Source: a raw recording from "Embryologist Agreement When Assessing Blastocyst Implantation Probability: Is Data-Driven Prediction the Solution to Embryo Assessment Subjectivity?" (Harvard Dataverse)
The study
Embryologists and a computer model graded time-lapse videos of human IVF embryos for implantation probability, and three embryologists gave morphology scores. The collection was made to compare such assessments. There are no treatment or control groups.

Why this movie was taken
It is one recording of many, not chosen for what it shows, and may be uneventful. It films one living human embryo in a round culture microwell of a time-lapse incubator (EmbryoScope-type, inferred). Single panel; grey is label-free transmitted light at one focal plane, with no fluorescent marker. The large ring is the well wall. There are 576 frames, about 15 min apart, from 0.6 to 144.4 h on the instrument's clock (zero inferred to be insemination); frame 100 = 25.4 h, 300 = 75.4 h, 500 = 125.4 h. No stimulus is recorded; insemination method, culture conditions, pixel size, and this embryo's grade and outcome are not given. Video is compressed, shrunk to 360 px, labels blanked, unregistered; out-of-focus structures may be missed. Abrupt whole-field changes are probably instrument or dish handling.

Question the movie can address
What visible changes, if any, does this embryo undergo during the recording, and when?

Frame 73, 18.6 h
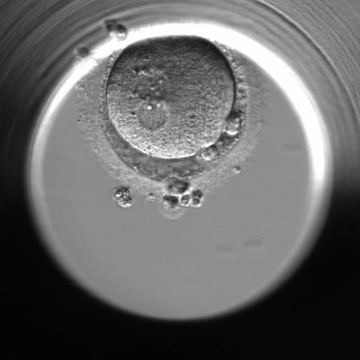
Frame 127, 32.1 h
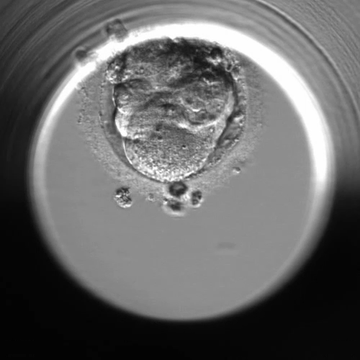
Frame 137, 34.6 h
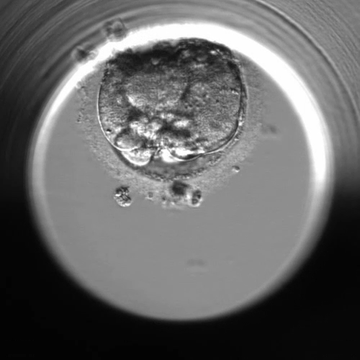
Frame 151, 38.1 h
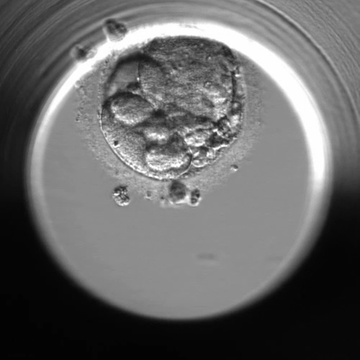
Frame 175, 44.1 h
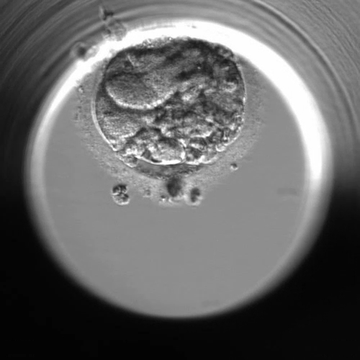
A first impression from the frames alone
The cortex fragments while both pronuclei are still intact, about 4 h before the first furrow. The notes record cortical retraction from about 26 h and a fragment cluster by 26.9 h, with both pronuclei present until 28.1 h. At 29.1 h the sheets show a smooth, round cell beside the finished cluster. Fragmentation in human embryos is usually linked to mitosis and cytokinesis. Here one sector of cortex sheds first and the cell then becomes calm again. Pronuclear loss near 28.4 h is also rather late for a human zygote, so cortical contractility may have started on schedule while nuclear envelope breakdown lagged. That decoupling is inference.

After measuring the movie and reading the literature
Human zygote sheds fragments before its nuclei dissolve
In one of four human one-cell embryos examined, one side of the cell pulled away from its shell and pinched off a cluster of fragments while both parental nuclei were still visible, about four hours before the cell first divided.

The order of events is real in this embryo, one of four examined. The cause is untested: no other focal planes, actomyosin or cell-cycle marker, or wider survey was available.

For about nine hours this two-pronuclear zygote kept a nearly steady outline. From about 25 h its upper-right edge moved inward by 21-23 px of a cell about 125 px wide. Not all of this is local retraction. Hand outlines show the whole cell moving 11.8 px away from that side, with its width on that axis falling only from 122 to 117 px. At 26.6 h a bleb grew from the withdrawn edge into a gap that had been empty, and by 27.6-27.9 h it was a separate-looking cluster, about 7% of the cell's area in this plane. Both pronuclear outlines are visible to 28.1 h and absent at 28.4 h. The first furrow came at 30.9 h.

Handling does not explain it: the well moved no more than 0.4 px and the frames are distinct. The fragments were seen in raw frames, not averages. Compression and a single plane could hide a thin bridge or earlier out-of-focus material, but would not make a growing, lasting cluster. The large polar body stayed separate. Small blebs beside it remain unexplained.

None of three comparison embryos did this. Before pronuclear loss their largest inward edge movements were 7.0, 2.5 and 6.0 px, against 21.0 px here with the same tracker. They lost pronuclei at 19.6, about 20.7 and about 22.8 h. Two fragmented at or after cleavage, and one flattened its cortex mildly after breakdown.

The first reader's mechanism is weak. Pronuclear loss was late relative to three of three comparisons, but so was the retraction, which began after all three had already lost their pronuclei. That argues against a cortex on schedule beside a delayed nucleus. Once pronuclei dissolved, the 2.5 h to furrowing was ordinary. An early pre-mitotic contraction, an exaggerated interphase shape cycle (PMC8713988) and repositioning of the cell remain possible triggers.

The record does not mention this, and the source paper was not available. The nearest work opened is a review citing pronuclear-stage and one-cell fragmentation (PMC11092204). What is left is a timed order in one embryo. It sits awkwardly with a review stating that fragments appear only after micronuclei (PMC10875028), though chromosomes were not imaged here. The later cavity at 144 h in the supplied sheets shows only that this embryo continued to develop. Ordinary in kind, unusually clear in timing.

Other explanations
1. Polar body breakup: main polar body intact and separate. About 0.03 for the main cluster; possible for the small blebs beside it.
2. Drift, refocus, repeated or spliced frames: excluded at this level. About 0.01.
3. Material already present out of focus, moved into view: gains some weight because the whole cell did move 11.8 px; against, the gap is empty at frames 101-104 and the bleb grows from the edge at 105-107. About 0.05.
Triggers, not told apart by this movie and compatible with the best explanation:
4. Early mitotic-entry contraction preceding visible PNBD: one control flattens only after PNBD. About 0.3.
5. Exaggerated interphase shape cycle (PMC8713988), with tearing from zona adhesion: about 0.35. Adhesion not visible.
6. Osmotic or whole-cell repositioning without active cortex: about 0.2, fits the displacement.
7. True decoupling of cortical and nuclear timing: about 0.15.
Meiotic aneuploidy (Chavez 2012, via PMC11092204) may underlie any of these; no ploidy data.

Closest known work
Nearest opened: PMC11092204 (passages), systematic review. Same: cites Van Blerkom 2001 for fragmentation followed by time-lapse and EM from the pronuclear stage (dynamic blebs; detached 'definitive' versus 'pseudo' fragments) and Chavez 2012 for fragmentation at the one-cell stage linked to meiotic errors. Differs: passages read give no frame-by-frame order against PNBD. Those primary papers were not read (Chavez 2012 not open), and may contain it.
PMC10875028 (passages), review: says fragmentation likely responds to chromosome mis-segregation and appears only after micronuclei form. Differs: here it precedes first mitosis and no micronucleus is seen in one label-free plane, which cannot exclude one.
PMC8713988 (passages): mouse zygote shape cycles in interphase and around envelope breakdown, sporadic in abnormal human zygotes. Same: surface shape changes before breakdown. Differs: no shedding in passages read.
PMC11989818 (passages): second polar body fragmenting or ruffling before first cleavage; PNBD-to-cleavage 2.57 h in the static group. Differs: here the zygote itself sheds.
PMC6077517 (passages): heavily fragmented embryo gave a live birth; fragmentation on day 2, not timed to PNBD.
Left as new: only a clean timed order in one embryo.

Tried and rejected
- Drift or repeated frames: rejected.
- Breakup of the large polar body: rejected for the main cluster.
- One envelope lost first: rejected; both outlines at frame 111.
- Third pronucleus: faint ring in frame 73 absent from adjacent averages.
- Purely local retraction of about 22 px: narrowed; about half is whole-cell displacement.
- Loss of cell size: not detected by hand outline.
- Same event in 3 other movies: 0 of 3.

